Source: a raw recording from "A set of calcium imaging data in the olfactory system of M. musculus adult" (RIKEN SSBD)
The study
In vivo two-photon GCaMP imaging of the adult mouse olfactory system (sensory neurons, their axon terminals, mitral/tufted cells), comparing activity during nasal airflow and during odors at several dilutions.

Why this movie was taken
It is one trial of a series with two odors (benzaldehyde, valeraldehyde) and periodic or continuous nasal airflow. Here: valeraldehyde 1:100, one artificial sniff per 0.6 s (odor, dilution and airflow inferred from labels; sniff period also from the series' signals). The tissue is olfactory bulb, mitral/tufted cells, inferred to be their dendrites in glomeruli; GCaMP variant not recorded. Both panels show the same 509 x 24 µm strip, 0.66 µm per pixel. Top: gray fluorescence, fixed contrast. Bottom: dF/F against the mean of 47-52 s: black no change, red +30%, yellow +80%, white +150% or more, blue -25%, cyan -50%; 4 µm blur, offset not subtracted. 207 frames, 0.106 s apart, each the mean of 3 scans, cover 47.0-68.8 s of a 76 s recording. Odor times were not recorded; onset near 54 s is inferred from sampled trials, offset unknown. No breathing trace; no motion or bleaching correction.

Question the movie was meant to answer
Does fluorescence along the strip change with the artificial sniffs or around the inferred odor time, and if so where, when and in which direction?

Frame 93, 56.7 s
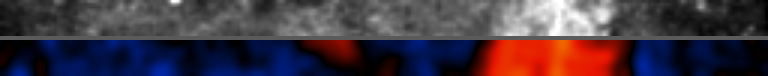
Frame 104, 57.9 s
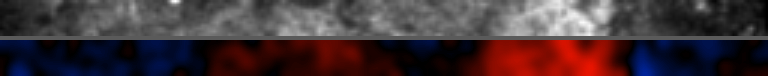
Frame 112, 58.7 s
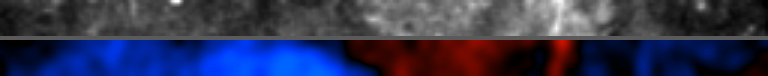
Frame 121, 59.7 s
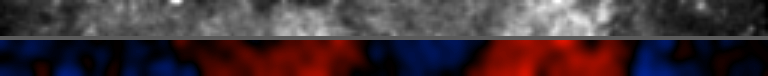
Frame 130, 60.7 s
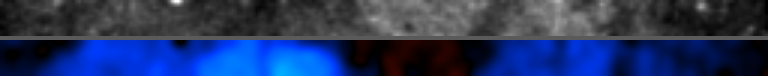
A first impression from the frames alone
Probable odor reverses the sniff-by-sniff order of two glomerular patches, from the first affected sniff. Before odor the second patch trails the fourth by about 20 ms. At 54.7 s it is already about 17% above its mean while the fourth is still about 13% below. It then peaks and falls first on each sniff (57.3, 58.0, 59.3, 60.2 s) until 61.5 s, when the old order returns. Its swing size is nearly kept (about +10/-29% against +/-23%), so the response moves earlier and lower and does not simply shrink. The advance shows on the first affected sniff and both rise and fall are early. Inhibition built up over several sniffs therefore cannot be the whole cause; an earlier, briefer sensory burst is a simpler inference. The mean would then fall although the glomerulus is excited, which fits the notes' report of a calcium increase there under continuous airflow. Mean dF/F could thus misreport the sign of the input.

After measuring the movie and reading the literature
Odor shifts glomerular timing in opposite directions
In both trials of one smell, one spot in the olfactory bulb responded about 50 ms earlier in each artificial sniff and another spot about 55 ms later, which reversed their order while the first spot's average signal fell.

Without odor, each artificial sniff drives a calcium wave in several glomerulus-like patches, and the second patch follows the fourth by 14-18 ms. During valeraldehyde the order is reversed in 10 of 10 sniff windows in each of the two pulsed-airflow trials, and in 0 of 22 odor-free windows in each. Simulated averaging and sampling, with a drop in size but no true shift, give no more than 15 ms, so the display processing did not make it.

The first reader saw the second patch moving. In the steady state that is only half. Timed against the sniff clock, which resumes its old phase after odor, the second patch is 43-58 ms early and the fourth 54-55 ms late; the first patch settles close to its old timing after an initial burst. On the first odor sniff, however, the reader is right: the second patch leads by 140-157 ms and the fourth has not moved. The fourth patch's delay builds over the next few sniffs.

What causes this is untested: there is no blank trial and no recording of sensory input. The second patch exceeds its odor-free cycle in all 11 early-phase frames and falls below it in all 37 late-phase frames across the two trials, which suggests early excitation plus a weaker later response. A true shift and an early burst with a weaker airflow response fit equally. Late inhibition with a raised offset fits almost as well in one trial. The jump on the first sniff also occurs with benzaldehyde, 2 of 2, before that odor silences the patch; a valve contribution to that jump stays open. The 'nearly kept' swing fails on the second sniff, which is reduced to 0.31 and 0.52.

Valeraldehyde lowers the patch's mean in both pulsed trials and raises it in the one continuous trial. Displayed brightness during odor is similar, but baselines differ, so the sign of mean dF/F probably depends on airflow-driven baseline activity. Against this, a glutamate study rarely found suppressed calcium with excited glutamate (PMC8059884).

The nearest opened paper, PMC12506969, summarises the probable source, Iwata 2017, as showing that odors shift the phase of airflow-driven glomerular activity. I could not open the source. The observation is solid for one field and one odor; its core is most likely the source's own result. What may be left is the order in which the two shifts develop and the flow-dependent sign.

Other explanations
1. Late-cycle inhibition as sole cause. For: lower mean and trough, sniff-2 collapse, R2 0.94 in 103. Against: early excess in 7 of 7 and 4 of 4 frames; +36 and +40 SD on the first sniff, before inhibition can build up. About 10%.
2. Valve switch or changed airflow. For: no blank trial; an early first-sniff P2 signal with both odors, 4 of 4 periodic trials, so a valve part in that first jump is open. Against the sustained shift: P1 fixed, P2 early and P4 late in the same sniffs; clock recovers. About 7% for the sustained shift; perhaps 25% for some contribution to the first jump.
3. The reversal is mainly P4's delay. True for about half of the steady shift, false on the first sniff, where P4 moves -6 ms.
4. Circuit origin of P2's early part (disinhibition, external tufted drive): not separable, about 40%.
5. Averaging, sampling, gamma, motion or mixing. Against: simulation bias 0 +/- 4 ms, gamma check, small motion, uniform phase in P2. Under 2%.

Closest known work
Nearest opened: PMC12506969 (passages read). It states the Iwata 2017 result that odors shift the phase of airflow-driven glomerular oscillations. Same: the phenomenon. Differs: it gives no sniff-by-sniff data of this kind in the passages read; its own topic is airflow discrimination.
Iwata 2017 (no PMC id, not opened): probable source.
PMC7378796 (passages read): odor advances putative mitral spikes (269 to 207 ms after inhalation) with raised firing; here the mean calcium falls and another glomerulus is delayed.
PMC3260228 (passages read): most mitral/tufted cells redistribute spikes within the breathing cycle without significant rate change; spikes, not glomeruli.
PMC8059884 (passages read): calcium suppression was rarely seen with excitatory glutamate (2 of 72 in anesthetized mice), which speaks against an excited yet mean-suppressed glomerulus; suppression was measured after slow filtering, without phase.
PMC6597857 (passages read): detection of suppression depends on baseline activity; rapid feedforward inhibition may shape latency.
Left as possibly new: P2's lead present at once while P4's delay builds over sniffs, and the flow-dependent sign of the mean. Neither could be checked against the source.

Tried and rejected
Raw scans are not available; folding on the 0.5984 s clock was used instead. Rejected: offset only, and offset plus gain (R2 at most 0.74). Not rejected: shift against early pulse plus reduced gain; late negative pulse with raised offset in 103. Templates of shifted baseline, continuous-flow response and their sum do not separate. Registration on 98, 99 and 100 failed because the pattern itself changes, so motion is checked only in 102, 103 and 96. Patches 3 and 5 oscillate too weakly for phase claims. On the first sniff P1's large burst gives +74 and +89 ms and -64 and -40 ms on the second, so 'P1 fixed' holds only from about the fourth sniff, the third being -15 and -6 ms. Ten searches did not reach the probable source.

